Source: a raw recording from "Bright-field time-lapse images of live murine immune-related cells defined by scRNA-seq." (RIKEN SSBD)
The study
Single live mouse cells were filmed in bright field, then isolated by an automated cell picker and profiled by single-cell RNA sequencing, which gave each cell its type. One set covers three cell lines (T cell, leukemia, hematopoietic progenitor), apparently imaged as a mixture (inferred from the file name); the other covers primary blood CD4+ T, CD8+ T and B cells.

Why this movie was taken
It is one of many single-cell recordings pairing label-free images with a sequencing-defined type; this cell was assigned to the T cell line. Greyscale transmitted light, Nikon Ti2-E, 20x objective, one focal plane; brightness is optical contrast and depends on focus, not a reporter. 30 frames, 1 min apart, 0 to 29 min. The field is a 32 x 32 µm crop, enlarged 4x from 100 x 100 px (0.08 µm per pixel as shown), with fixed contrast and no frames dropped or averaged. The crop appears re-centred on the cell in each frame (inferred), so travel across the dish cannot be read. No treatment or stimulus is recorded; medium, temperature and substrate are unknown. The recording was not chosen for any event and may be uneventful.

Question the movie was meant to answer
What do the outline, size and internal texture of a live T-line cell look like over 29 min, and do they change?

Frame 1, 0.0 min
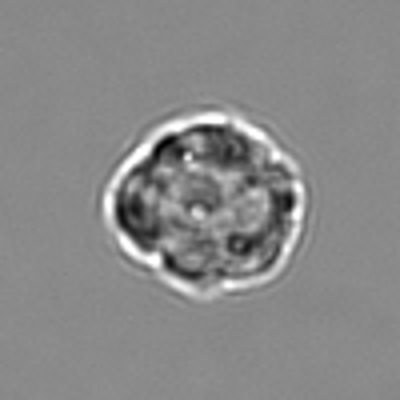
The subject is a single living mouse T-line cell, a lymphocyte kept in a proliferating state. It is about 15 µm across including its bright edge, roughly twice the diameter of a resting blood T cell, as expected of a cycling lymphoblast with a large nucleus and a rim of cytoplasm. In such cells, a thin actin–myosin cortex pulls on the membrane. Local actin assembly pushes out ruffles, and where the membrane detaches from the cortex, cytoplasmic pressure can raise a bleb. With no recorded stimulus, the movie tests how much this machinery reshapes a cell at baseline, and whether size and internal texture hold steady.

At the start the cell looks intact: a continuous, sharply refracting boundary encloses richly structured contents. It is neither a smooth sphere nor a polarised crawler, since its outline is gently scalloped, with broad lobes separated by shallow indentations and no clear front or tail. Those lobes probably reflect uneven cortical tension or low protrusions. The paler, finer-grained middle is probably nucleus, and the compact spot within it could be a nucleolus or an overlying granule. Dark patches and a small ring-shaped body near the periphery probably mark organelle-rich cytoplasm and a vesicle or lipid droplet, though contrast from one focal plane cannot identify them.

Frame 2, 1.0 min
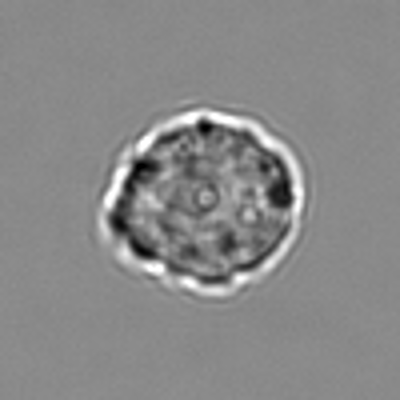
The cell remodels the fine relief of its surface within a minute while keeping its overall size and shape. The broad lobes have given way to smaller, more closely spaced scallops, roughly doubling the number of shallow dips around the edge, but the outline as a whole is no rounder and its projected area differs by only a few percent. Redistribution of the existing membrane and cortex, rather than swelling or shrinkage, is therefore the likelier cause. Actin networks in lymphocytes turn over in seconds to tens of seconds, so one minute is long enough for low lobes to subside and others to form. On one flank the edge has become broken and partly doubled, with dark patches just inside, probably from a ruffle or small folds overlapping the cell body.

The interior has changed more than the outline. The central spot now sits inside a neat ring, and the dark-walled ring near the periphery is gone from its place, while a bright-centred one lies nearby. Organelles may have moved, but a slight roll of the cell or a focus shift could also do this, so neither body can yet be called a nucleolus or a vesicle.

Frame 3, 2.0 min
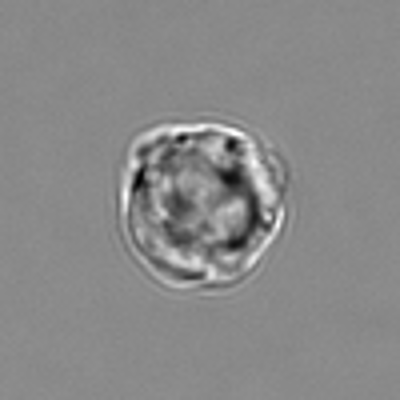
The cell has pushed out a thin, pale bulge on one flank while the rest of its outline has become smoother and more compact. The bulge is about 5 µm long and stands roughly 1–2 µm beyond a bright band, with a dark, curved boundary of denser contents behind it. Its faint wall and clear interior suit a bleb, where pressure drives organelle-poor fluid under detached membrane. A thin actin-driven ruffle seen edge-on would look similar, and a single frame cannot separate them.

The footprint has narrowed from about 16 to 14 µm across. If the cell had shrunk equally in all directions, it would have lost about a third of its volume in a minute, which is unlikely without an osmotic shock. Contraction into a taller shape is more plausible, but the thinner bright edge also suggests a focus change, which could account for part of the narrowing. The central ring has vanished among coarser patches, probably because the cell rolled or a different plane is now in focus, so its identity remains open.

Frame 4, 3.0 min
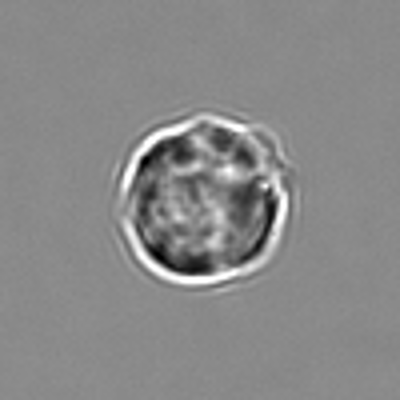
The cell has rounded up and kept most of its new compactness, while the pale bulge persists in a flatter form. The footprint is about 13–14 µm across. Its projected area has regained roughly a tenth since the last minute but is still some 15–25% below the starting value, although the bright edge is strong again. A focus shift may therefore explain part of the earlier narrowing, but probably not all of it. A taller, rounder shape held by cortical tension fits the rest.

The bulge now hugs the flank as a thin, wispy flap, further round the edge. A bright granule beside it has apparently moved the same way by roughly 2.5 µm, suggesting that the cell, or its cortex, turned slightly. The flap's angular outline leans toward a ruffle or fold, but a bleb being pulled back in after its cortex reassembles could also flatten like this.

A low peak has risen nearby, probably a new local protrusion. Rounded dark bodies lie beneath it, perhaps vesicles or organelle clusters, while the finely mottled middle is still probably nucleus.

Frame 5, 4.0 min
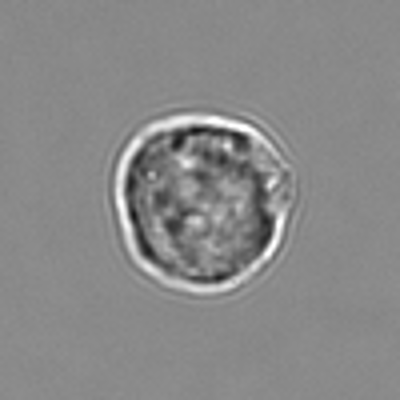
The cell keeps remodelling the same flank. The thin flap has become a broader pale cap, about 6 µm long and 1.5–2 µm deep, between a faint outer edge and the dark boundary of the denser cell contents. Its upper part now merges smoothly with the main outline, while its lower part remains faint and uneven. This weakens the earlier idea of a bleb simply being pulled back in. Cytoplasm may have refilled the protrusion, or a ruffle may have spread or folded over. The bright granule that lay beside the flap has moved by less than 1 µm, if it is the same one, and now sits within the cap because the cap has spread around it. That argues against a purely clear, fluid-filled bleb, unless the granule lies above or below it.

The low peak seen a minute ago has gone, so it was short-lived, as expected of a small protrusion losing its actin support. The footprint is about 14 µm across, only slightly wider than before, which could be mild relaxation or focus. Finer, more even internal texture could likewise reflect cell rotation or a different focal plane.

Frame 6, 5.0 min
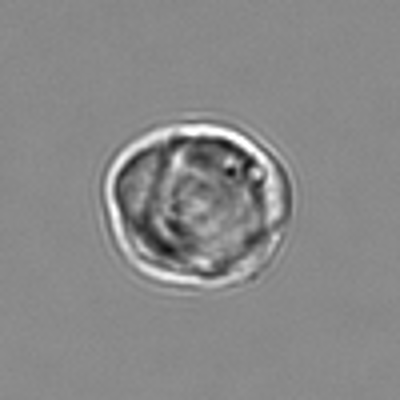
The cell has drawn out into an oval, about 15 µm long and 13 µm across, from a nearly round 14 µm, while its projected area is almost unchanged. Redistribution of contents under uneven cortical tension explains this better than swelling, although a non-spherical cell rolling over would look similar.

Protrusive activity is no longer confined to one flank. The old cap is now a smoother, narrow pale crescent, with a second pale pocket further round. Opposite it, a fine-textured lobe about 3 µm deep lies outside a dark, curved boundary. Such organelle-poor compartments suit broad blebs or lobes filled with cytoplasm, but a fold overlying the cell could also draw that boundary.

The denser body between them has a rounded, finely textured middle, probably nucleus. Two compact, highly refractile granules sit at its edge, perhaps lipid droplets or vesicles. One may be the granule seen within the cap, which would place it beside that protrusion rather than inside it.

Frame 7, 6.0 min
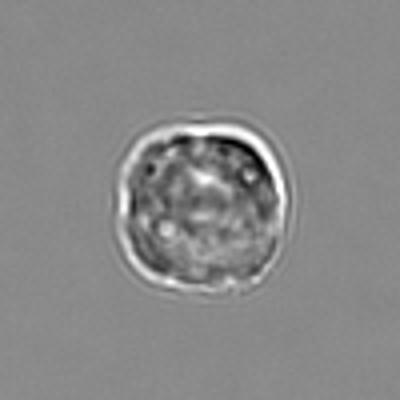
The cell has lost its oval form within a minute and rounded up into a slightly boxy body about 13.5 µm across. Its projected area is unchanged to within a few percent, so this looks like another redistribution of contents rather than a true loss of volume.

The broad lobe and its dark inner boundary are gone, as are the opposite pale crescent and pocket, and granular contents now reach almost to the edge all round. In other cells, blebs retract over about one to two minutes as an actin cortex re-forms and contracts beneath the membrane (PMC4632591), so retraction and mixing of cytoplasm fit the timing. Rolling, which would hide a lobe above or below the cell, could look the same. The edge near the former pocket is still beaded and broken, probably from small residual folds.

One refractile granule remains on its original flank, but its neighbour is no longer distinct, and a larger bright body appears on the opposite side. Because texture changed throughout, rotation or focus probably contributes, and the nuclear outline can no longer be traced.

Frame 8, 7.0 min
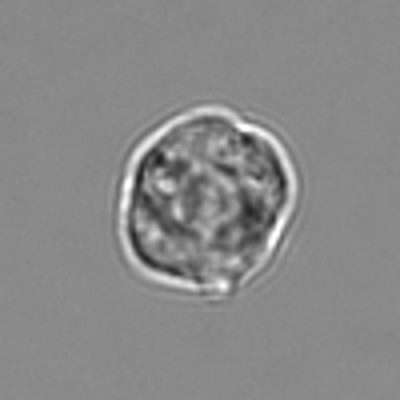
The cell has left its compact form and pushed out a broad, low lobe at one end, stretching to about 15 µm long and 14 µm across. The lobe is some 5–6 µm wide and stands roughly 1 µm beyond the earlier outline, with a sharp notch at one side. A cortex that yields in one sector while staying tight next to it would give this shape. Unlike the earlier pale cap, the lobe contains fine granular material and has no clear dark boundary at its base, so cytoplasm appears continuous with it. That favours a cytoplasm-filled lobe over a fresh, clear bleb.

The opposite end has tapered between straighter flanks, and its beaded edge is now mainly one bright spot beside a gap, probably a small fold or gathered membrane. The footprint is slightly larger, which flattening could explain without added volume.

A rounded region about 4–5 µm across, edged by curved bands, now occupies the middle. It could be part of the nucleus or a nucleolus, but the wholesale change in texture means rotation or focus could have revealed it.

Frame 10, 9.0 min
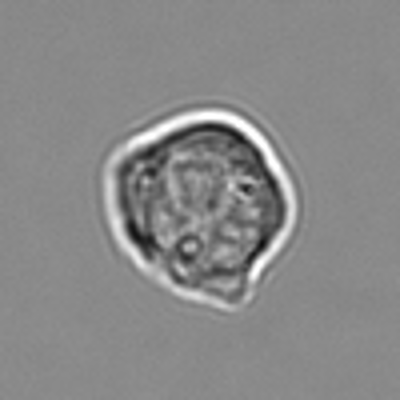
The cell swaps one set of protrusions for another and ends with a single wedge-like projection. The broad lobe of 7 minutes first broke into smaller bulges, one about 3.5 µm wide, with a dark band dividing pale peripheral cytoplasm from the denser body. A minute later that end was a smooth arc, consistent with cortical tension pulling the bulges back in.

At the opposite end, close to the earlier bright fold, a low rounded lobe rose and then sharpened into a corner about 2–3 µm deep, with a concave flank and a dark line across its base. The angular tip favours actin-driven protrusion or a tethered fold over a pressure-rounded bleb. The smooth end and pointed end give a hint of polarity, but not evidence of crawling.

The cell now spans about 16 by 15 µm, and its projected area has risen by about a tenth in the last minute, back to the value at the start. The wedge alone does not account for this, because the rest of the body broadened as well. The bright edge has also thickened, so flattening or a focus change is a likelier cause than a rapid uptake of water. A crisp ring about 2 µm across near the projection is probably a vesicle or lipid droplet, perhaps brought into view by rotation or focus.

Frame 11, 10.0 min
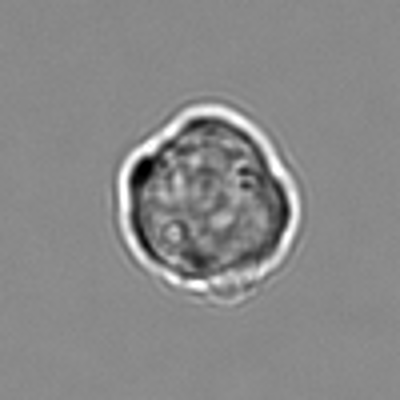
The cell is drawing its wedge-like projection back in, while its cortex reshapes other sectors. What remains of the wedge is a faint, crumpled flap about 4 µm long and 1.5–2 µm deep, and the denser body now closes behind it along a smooth, dark arc near the line that crossed its base. Loss of actin support, leaving slack membrane to fold, would fit the wrinkled texture better than a smooth, pressure-filled bleb. The hint of polarity has faded with it.

Shallow indentations on both flanks now set off a rounded end and a low shoulder. The intense dark spot in that shoulder is probably light bent by its curved surface, though dense contents are possible.

The ring-shaped body persists, favouring a real vesicle or droplet. It has shifted about 1.5 µm away from the flap, while the dark granules on the far flank have barely moved. Simple in-plane rotation therefore cannot explain it; cytoplasmic flow or out-of-plane rolling could.

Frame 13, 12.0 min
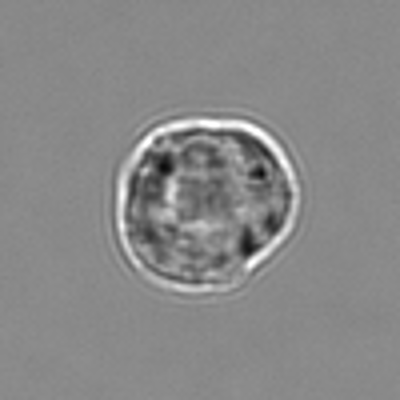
The cell resorbs the remains of its wedge and rounds up, but only after another sector briefly protrudes. By 11 minutes the crumpled flap had shrunk to a small pale pocket, while the dark shoulder on the neighbouring flank had sharpened into a corner, making the cell roughly diamond-shaped. A minute later that corner had gone too. Low protrusions here rise and fall within one or two minutes, consistent with local cortical assembly and contraction out of step around the cell.

The footprint is now about 14 µm across, mainly because its corners are lost. Near the former flap, a straight edge ends in a notch beside a smooth lobe. Granular contents reach close to the lobe's faint rim, suggesting cytoplasm filled it, though an overlying fold could also make the notch.

A dark granule stays on its usual flank, shifting by about 1 µm, but the ring-shaped body is no longer distinct, probably through rolling or defocus. A finely textured centre, about 5 µm wide, appears in both later views and may be part of the nucleus.

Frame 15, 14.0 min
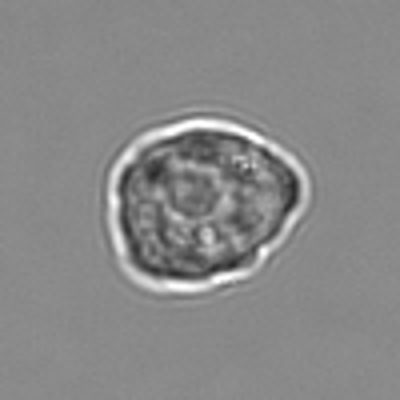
The cell breaks its rounded form again, extending one flank into a blunt, tapered lobe. At 13 minutes it was still about 14 µm across, but a pale pocket roughly 2 µm deep had appeared on that flank, outside a dark, curved boundary. A minute later the flank reaches outward, lengthening the cell to about 16 µm at almost unchanged width, and the boundary is gone. A likely sequence is local yielding of the cortex followed by cytoplasm filling the space, though actin-driven extension or rolling could look similar.

Beside the lobe, the notch softened into a shallow dip and then returned as a kinked edge, probably marking a persistent fold or a stiffer patch of cortex. The brighter, thicker rim suggests a focus change that may exaggerate the slightly larger footprint.

A rounded central body about 4 µm across, with a pale border, is now clearer. It resembles the earlier central feature and could be part of the nucleus or a nucleolus. Refractile granules cluster near the lobe's base, possibly vesicles or lipid droplets.

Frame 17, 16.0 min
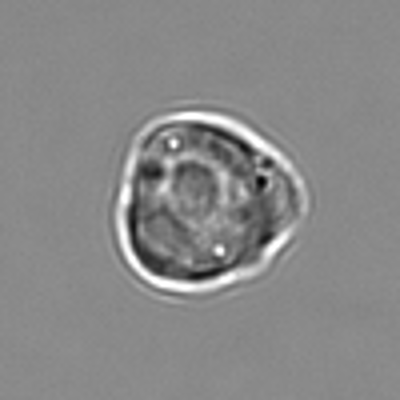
The cell repeats its lobe cycle on the same flank, this time without much internal rearrangement. By 15 minutes the tapered lobe had broadened into a blunt, rounded end and the kink beside it had smoothed. A minute later the end narrowed again, the kink returned, and a pale crescent appeared at the lobe's tip outside a darker band, while the opposite flank straightened. Organelle-poor cytoplasm probably fills the tip as neighbouring cortex contracts, but an overlying fold could look similar. The recurring kink supports a persistent fold or stiffer patch. The cell is now about 15 by 14.5 µm, so swelling need not be invoked.

The 4 µm central body survives all three views, which makes it a real structure rather than a chance focus pattern. It is small for a lymphoblast's whole nucleus; a large nucleolus fits better, though a vacuole remains possible.

The cluster near the lobe has turned from bright to dark and moved roughly 2 µm with the lobe's base. Droplets or vesicles changing height could reverse contrast this way.

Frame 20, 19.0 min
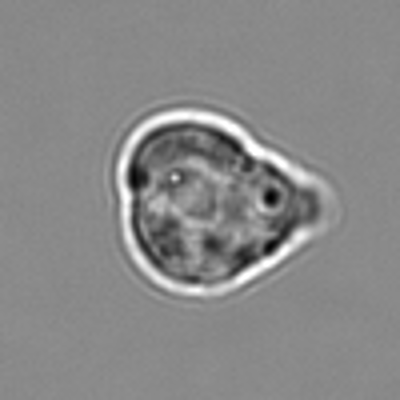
The cell abandons its blunt lobe and builds a narrower, longer projection on the same flank. By 17 minutes the lobe had mostly drawn in, leaving a thin, wrinkled tip. A minute later the body was rounder, about 14 by 15 µm, with a single 2 µm knob on a narrow neck. That shape suits a small bleb through a local gap in the cortex, although a curled membrane fold could look similar.

By 19 minutes the flank tapers into a cone with a pale cap, stretching the cell to nearly 18 µm. Concave shoulders and granular contents extending into the cone suggest that cytoplasm entered it, perhaps pushed by contraction around its base, while new actin could have widened the tip. A dark-cored granule lies within the cone, probably carried outward.

This is the clearest polarity so far, but the re-centred crop cannot tell a leading protrusion from a trailing uropod. The 4 µm central body persists, blurring briefly at 18 minutes, so the deformation remains mainly peripheral.

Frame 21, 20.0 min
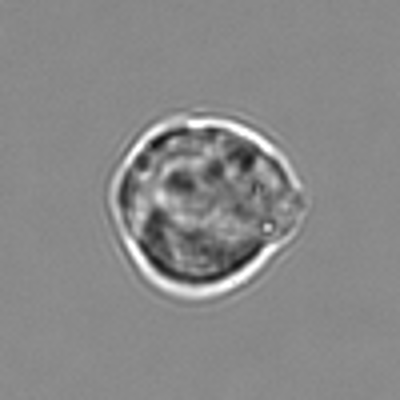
The cell pulls most of its cone back in within a minute, shortening from nearly 18 to about 16 µm at almost the same width. The concave shoulders have largely filled out, as expected if cortical tension returned cytoplasm to the body. A low remnant about 5 µm wide persists at the former tip, with a faint rim and fine granular contents. It probably contains residual cytoplasm under a weakly refracting edge, or slack membrane folded over the body. Such rapid loss argues against a stable uropod or sustained leading edge, so the polarity was transient.

On the opposite side, the indentation has smoothed out, while a step in the rim on a neighbouring flank may mark a new overlapping fold. The dark-cored granule is no longer distinct; a small bright one lies about 2.5 µm away at the remnant's base. It could be the same body at another height, or a different granule. Curved bands still surround part of the centre, but the 4 µm body has lost its clear border, so rolling or defocus probably contributes.

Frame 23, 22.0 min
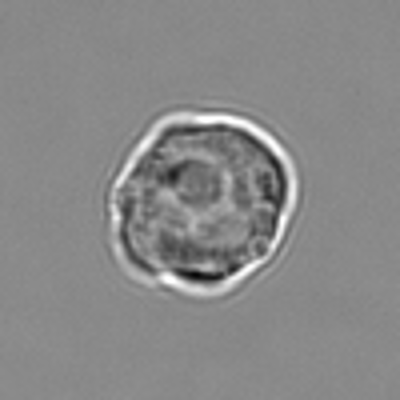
The cell completes the retraction of its cone, then begins deforming elsewhere instead of settling into a sphere. By 21 minutes the remnant had merged into a nearly round body about 14.5 µm across, leaving only a bright bead, probably gathered membrane, while the opposite flank bore a faint-edged, pale low bulge. A minute later that flank has a kinked edge, and beside it a low lobe about 6 µm long ends in a sharp step in the rim. Local cortical yielding fits, though an overlapping membrane fold could make the same step. Straight facets elsewhere suggest uneven tension. The footprint is about 15 µm each way, so net swelling is not evident.

The 4 µm central body has regained its pale border, supporting a persistent structure that was temporarily obscured by rolling or defocus. Its identity is unchanged: large nucleolus or vacuole. A ring-shaped body near the retracted flank may be the earlier bright granule at another height, but continuity was lost at 21 minutes.

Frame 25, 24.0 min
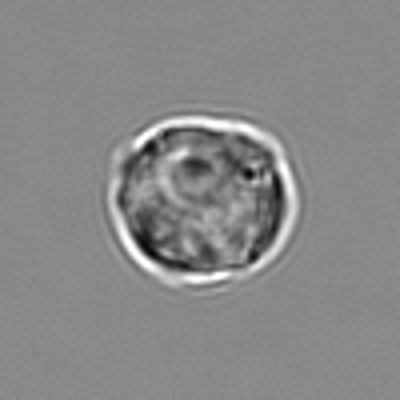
The cell inflates the lobe on its kinked flank and then pulls it in within a minute. At 23 minutes the two deformed areas there had merged into a squared lobe about 9 µm wide and 3 µm deep, with a faint, beaded rim and a dark, curved boundary dividing it from the denser body. A minute later that boundary is gone and the rim is mostly a smooth arc, leaving a faint patch at one corner, probably slack membrane. Cortical yielding followed by recontraction fits, though a ruffle collapsing would look similar. The footprint is now about 15 by 14 µm, so there is still no sign of net swelling.

The central body keeps its place, but its pale border is now a partial arc and its dark patch has shifted about 2 µm. Because arc and patch moved in opposite senses, simple in-plane rotation cannot explain this; tilting or defocus could. On the opposite flank, dark granules sharpened at 23 minutes, and one compact spot now lies further inward, perhaps carried by cytoplasmic flow or rolling. The ring-shaped body is no longer distinct.

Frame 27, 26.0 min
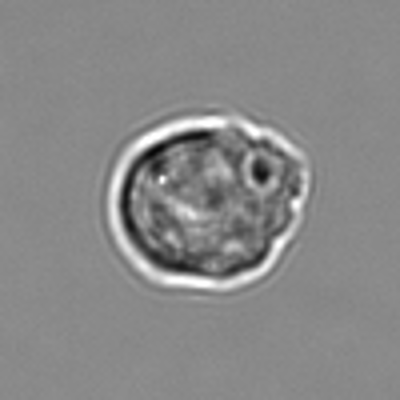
The cell shifts its protrusive activity from one flank to the opposite one. By 25 minutes the kinked flank, just smoothed, had pushed out again as a blunt lobe with straight shoulders; fine granular contents reached its tip, and a pale band crossed its base. A minute later that flank is a smooth, strongly refracting arc, while the former cone's flank bears an irregular lobe about 9 µm wide and 2 µm deep, bounded by a notch and a concave shoulder. Contraction on one side may have pushed cytoplasm toward a weaker sector opposite, though independent cortical cycles could look the same. The lobe's faint, beaded rim suggests folded membrane. The footprint is now about 16.5 by 14 µm and its area about a tenth larger, but the bright edge elsewhere has thickened too, so flattening or focus is likelier than swelling.

A dark granule near the new lobe keeps its position but gains a pale ring, now nearly 3 µm across. It is probably a vesicle or droplet at another height, rather than one that grew. The 4 µm central body has lost its clear outline, probably through tilting or defocus.

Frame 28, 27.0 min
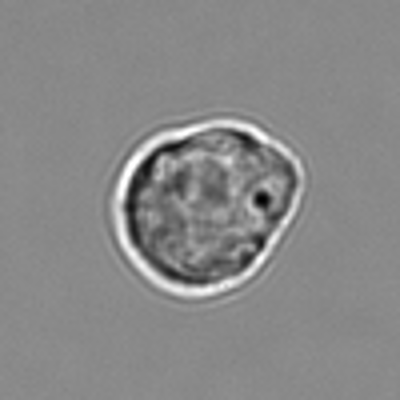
The cell consolidates its irregular lobe into a smooth, blunt corner within a minute. The faint, beaded rim has become a continuous, strongly refracting edge, and the notch and concave shoulder have flattened into a nearly straight flank. Slack or folded membrane was probably drawn taut as the cortex beneath it re-formed and contracted, although a fold rolling out of view could look similar. The lobe is only partly retracted, and the footprint, about 15.5 by 14 µm, again suggests redistribution rather than a change in volume. A shallow dip has appeared about a quarter-turn round the edge from the corner.

The dark granule moves about 2 µm along the lobe's flank while the corner itself stays near its old place, so cytoplasmic flow or rolling fits better than transport with the rim. Its core is now smaller and sharper within a narrower ring, supporting the view that height, not growth, changed its apparent size. A rounded, pale-bordered region has reappeared near the centre, probably the earlier central body returning to view.

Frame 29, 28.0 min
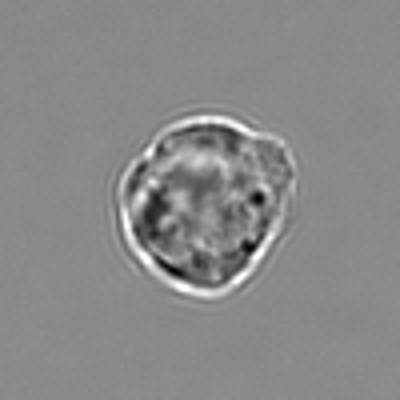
The cell loosens the corner it had just drawn taut and yields on another flank as well. The corner now forms a squared lobe about 4–5 µm wide behind a clear notch, with a thin, weakly refracting rim and fine, even contents. Organelle-poor cytoplasm has probably entered beneath a weakened cortex, although a flattened ruffle or fold could look similar. The consolidation at 27 minutes was therefore brief.

Elsewhere, the shallow dip has given way to a sharper notch about 4 µm further round, roughly a third of a turn from the lobe, beside a low bulge on the far side of the cell. Bright patches and a dark band now lie inside that bulge, perhaps displaced organelles or folded membrane. The footprint, about 14.5 by 15 µm, still suggests redistribution without net swelling.

The dark granule stays within about 0.5 µm of its place, and a dark body further along that flank also persists, so this side probably rolled little. Part of the pale arc around the centre remains, but the central body is again poorly outlined, probably through tilting or defocus.

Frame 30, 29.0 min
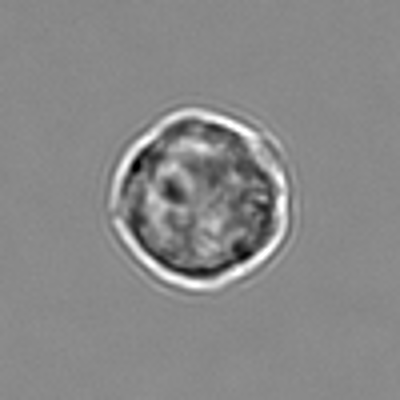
The cell pulls its squared lobe back in and smooths the notch beside its far-side bulge, ending as a rounded, slightly faceted body about 14–14.5 µm across. Only a pale strip about 4 µm long and 1 µm deep remains at the lobe, with a doubled rim. Rapid recontraction of the cortex, leaving slack membrane, fits, though a ruffle folding flat would look similar. A new break in the rim beside the former bulge shows that the surface has not settled.

The dark granule has given way to fine stripes, perhaps folded membrane or organelles at another height, while the dark body further along that flank persists. A dark core about 2 µm wide, inside a pale border, now lies off-centre; it may be the central body returning, but its identity remains open.

Over 29 minutes the outline changed every minute and the visible texture in most of them, without sustained swelling, lasting polarity or division. Restless cortical remodelling at roughly constant volume remains the likeliest account.

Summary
A mouse T-line cell balances cytoplasmic pressure and local actin assembly against a contractile actin–myosin cortex. Where the cortex yields or actin pushes, the surface bulges; recontraction draws it back. The movie shows shape only, so this mechanism is inferred from other cells, in which a bleb expands in 10–30 s and retracts in 1–2 min (PMC4632591); frames a minute apart catch only part of such a cycle. The cell began scalloped (0–1 min), became more compact with a pale bulge (2–4 min), then formed an oval with pale compartments (5 min) that vanished by 6 min. A broad lobe (7 min) and a wedge (9 min) followed, and the cell was round again by 12 min. One flank then produced successive lobes (14–17 min), a knob (18 min) and a cone that stretched the cell to nearly 18 µm (19 min), mostly retracted by 20 min. Activity appeared on the opposite flank (21–25 min), then returned to the cone's flank (26–28 min). The cell ended rounded and slightly faceted (29 min). It neither divided nor held a lasting polarity, and granules and a central body came and went from view.

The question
The movie answers this partly. The outline changes every minute, by about 0.4 µm on average: compare the scalloped cell at 0 min, the oval at 5, the notched round cell at 12, the cone at 19 and the faceted cell at 29. Size shows one large, temporary change. The projected area fell by a quarter to a third between 1 and 2 min, was back near its starting value at 9 min, and then mostly varied by about 10%, ending some 10–15% below the start. Larger areas tend to come with a thicker bright edge, so flattening or focus probably contributes, and one plane cannot measure volume; constant volume is only the likeliest reading. Visible texture changes too, with little carry-over from minute to minute before 14 min, but at 14–18 and 21–23 min much of the pattern persists. Whether organelles truly rearrange is unresolved, because rolling and focus alter contrast. Three other cells of the same line also reshape within minutes, from about 0.3 to 0.8 µm per minute, so restlessness is not peculiar to this cell, though four cells cannot define the type.

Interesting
First, protrusions recur on one flank (14–19 min), beside a returning kink. The same side carried the pale cap at 3–5 min and the lobes at 26–28 min, and its edge moved most overall, although rolling means it may not be the same patch of cortex throughout. This could mark a persistent weak or folded patch. I am moderately sure of the recurrence but unsure of the cause; handling stress could contribute. Membrane and F-actin or myosin reporters would separate blebs from ruffles. So would Arp2/3 inhibition: partial Arp3 loss lowers cortical tension in T cells, disrupts lamellipodia and promotes blebbing (PMC7028084), so ruffles should fade while blebs persist or increase. A viability dye would check health.

Second, one flank smooths as the opposite one bulges (25–26 min). Contraction may drive cytoplasm across the cell; waves of contraction are known to travel round mouse embryo cells (PMC8982894). Confidence is low. This is one exchange, and over the whole movie opposite flanks more often moved in or out together, as in any cell that elongates and rounds up. Re-centring also removes whole-cell shifts. Uncropped imaging every few seconds, with edge motion on opposite sides cross-correlated, would test it.

Third, a body about 4 µm wide inside a pale border is seen from 14 to 19 min and again at 22 min. A similar pale-bordered body is visible for much of the recording of another cell of the same line, so it is probably a normal structure. A large nucleolus would suit a growing lymphoblast, but a vacuole is possible. I am fairly sure it is real and unsure of its identity. DNA and nucleolar labels in z-stacks would decide.

